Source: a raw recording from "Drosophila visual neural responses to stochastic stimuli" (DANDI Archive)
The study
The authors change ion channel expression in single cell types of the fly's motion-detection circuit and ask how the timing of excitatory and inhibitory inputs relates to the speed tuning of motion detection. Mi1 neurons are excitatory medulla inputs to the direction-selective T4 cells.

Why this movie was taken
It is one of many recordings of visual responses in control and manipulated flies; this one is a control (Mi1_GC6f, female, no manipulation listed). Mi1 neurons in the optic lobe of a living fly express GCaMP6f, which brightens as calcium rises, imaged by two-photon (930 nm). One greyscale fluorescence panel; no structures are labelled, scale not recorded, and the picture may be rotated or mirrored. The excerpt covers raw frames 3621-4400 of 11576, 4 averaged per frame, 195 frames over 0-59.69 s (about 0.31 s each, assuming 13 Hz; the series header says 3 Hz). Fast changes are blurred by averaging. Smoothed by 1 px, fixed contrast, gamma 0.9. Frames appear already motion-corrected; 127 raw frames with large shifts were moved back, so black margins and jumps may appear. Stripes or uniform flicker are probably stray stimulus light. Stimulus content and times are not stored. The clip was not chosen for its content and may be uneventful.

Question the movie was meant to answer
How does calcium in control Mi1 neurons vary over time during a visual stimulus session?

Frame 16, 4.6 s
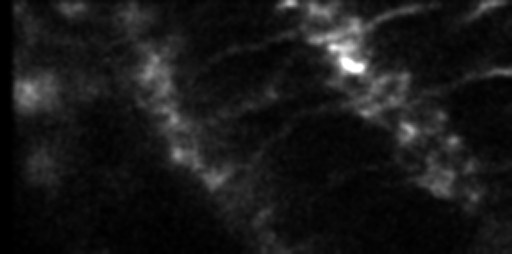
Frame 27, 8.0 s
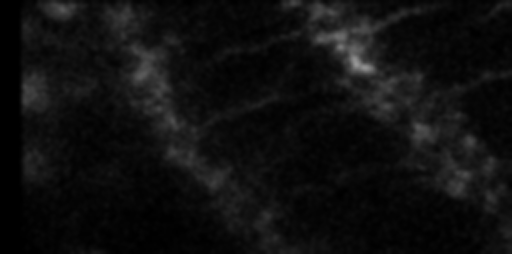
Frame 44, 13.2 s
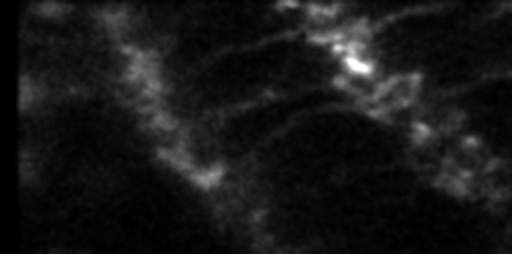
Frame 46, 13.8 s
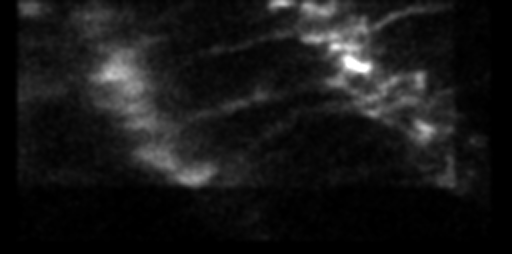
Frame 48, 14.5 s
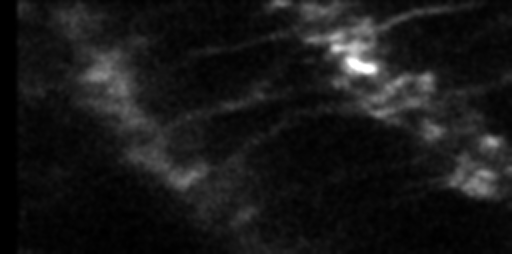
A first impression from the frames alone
Other columns may follow the strongly driven cells with a lag of up to a few seconds, as if the stimulus sweeps across the array. Seen in frames and notes: after arbor rises near 2.5, 12.3, 22.5, 32.5, 42.8 and 52.6 s, gains elsewhere appear at about 3.4, 12.6-13.2, 24.3-24.9, 34.5, 44.3 and 54.5-55.4 s. In the last cycle the lattice is strong at 54.5 s and the far cluster is prominent at 56.0 s, so the sequence runs outward from the arbor. The lattice also outlasts the arbor at 47.7 s. Inference: a slowly moving bright edge or drifting pattern would give shifted on periods in a retinotopic array, unlike the full-field flash favoured in the summary. Adaptation, a surround effect or local stimulus patches could also give lags. The early falls at 5.8 and 14.5 s do not fit a simple sweep, and the middle cycles coincide with movement.

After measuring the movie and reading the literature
Column delays seen, repeating outward sweep not shown
One fly visual cell brightens in a regular five-seconds-on, five-seconds-off rhythm, and other columns sometimes brighten later in outward order, but in only some of the cycles that could be measured.

Two tests that could settle this were not possible: the stimulus times are not stored, and the source paper could not be opened. What follows is one clip of one fly.

Mi1 neurons repeat once per column of the medulla, so a slow pattern crossing the eye should light columns in turn. The first reader suspected this. One arbor does switch on in 6 of 6 cycles, every 10.02 s on average, for about five seconds.

Do other columns follow in order? In 3 of 5 measurable cycles the best lag grows or holds from lattice to mid to far cluster, up to 2.5 s; in 2 of 5 it does not. By half-rise time, cycles 1 and 4 are strongly ordered and late, a combination found in only 2.6% of 76 other windows; cycle 6 is ordered but ahead of the arbor, and cycle 5 runs in reverse. In cycle 6, the stillest, the whole field brightens first, then the arbor, then the far cluster about two to three seconds later. So late gains are real, but a fixed outward sweep is not.

Several measurements go against a purely local reading. Pooled lag rises with distance. Taking out common signal leaves lags of 1.85 and 2.46 s to mid and far; taking out motion leaves small ordered lags; taking out both leaves no order. My search is also insensitive: a sweep of half the columns' own signal size was recovered in only 30% of trials. A weak sweep, or one changing direction between epochs, remains possible, at about 25%.

Raw-data handling could have contributed. The far patch moved over 19-32 px in the three ordered cycles, frames were shifted back with parts lost, four raw frames were averaged, the arbor is clipped, and the excerpt holds six cycles. These could distort lags, but not make the still cycle 6 sequence of whole arbors.

The likeliest account, at about 55%, is that each column follows light at its own place, on top of a common signal. The lattice and the arbor each vary with their own axons (r 0.75 and 0.91). In the same fly's other recording, neighbouring columns are nearly independent. Of 17 events in four further movies, one was ordered, though stepwise sequences are visible in both slowpoke flies. The visual cause itself is inferred, not shown.

The nearest opened paper, PMC13211874, already reports sustained Mi1 responses to five-second flashes and local receptive fields. Nothing here is established as new. A stimulus log would decide.

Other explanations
(1) Moving edge or pattern, in some cycles or with direction changing by epoch: for, ordered lag in 3 of 5 cycles, half-rise rho 1.0 in cycle 4, small ordered lags after motion regression; against, cycles 5 and 6, no lattice-far correlation after common-signal removal, no order after removing both. About 25%.
(2) Movement or focus makes the late gains: for, the far patch moved over 19, 32 and 27 px in cycles 1, 2 and 4, against 15 and 4 px in cycles 5 and 6, and order with motion and common signal removed is lost; against, motion regression alone leaves ordered lags, and cycle 6's far gain occurs while still. About 10% as sole cause; may contribute.
(3) Full-field flash with column-specific adaptation or surround delay: for, 10 s cycle here and 10 s modulation in other flies, and arbor-lattice lag of 0 after common-signal removal; against, weak, unrepeatable following by other columns. About 7%.
(4) Noise only: against, whole arbors and axons change over several frames. About 3%.

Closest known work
PMC13211874 (opened, passages only) is nearest: Mi1 GCaMP6f responses to full-field flashes, 5 s ON and 5 s OFF, are a transient then a plateau; local Mi1 receptive fields (about 16 degrees) were mapped with independent 5-degree noise bars. Same: cycle length like the arbor's, and local fields that predict column-specific timing. Differs: known stimulus, averaged cells, no lag along the array reported in the passages read.
PMC10256145 (opened, passages only): local steps on Mi1 with different surrounds; surround changes response amplitude and kinetics. Differs: 1 s steps.
PMC8371135 (opened, passages only): local receptive fields of Tm9, a different cell.
PMC3466426 (abstract only): blowfly medulla ensembles.
Left as new: nothing established; only an unexplained cycle-varying order in one clip.

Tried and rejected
Pooled lag against distance (Spearman 0.86, 0.90 and 0.79 over 0-13.5, 28.5-60 and 38-60 s) favours an outward trend, but neighbouring patches are correlated and cycles disagree, so its p values are not used. My first claim that zero lag among other columns excludes a sweep is withdrawn: common signal dominates it. My first claim that lattice simply leads arbor in cycle 6 is narrowed: the whole field brightens then. The first injected sweep was too easy and was replaced. First-band pairing was inconsistent: A04 tracked the arbor at r 0.83-0.84 over the longer segments, but a nearby fixed box gave -0.45 after frame-mean removal. Column periods in rec_15983196 were weak and mixed. In rec_15982578 and rec_15982362 some distant pairs had non-zero median lags (up to 2.46 and -1.54 s), not in steady order with distance.

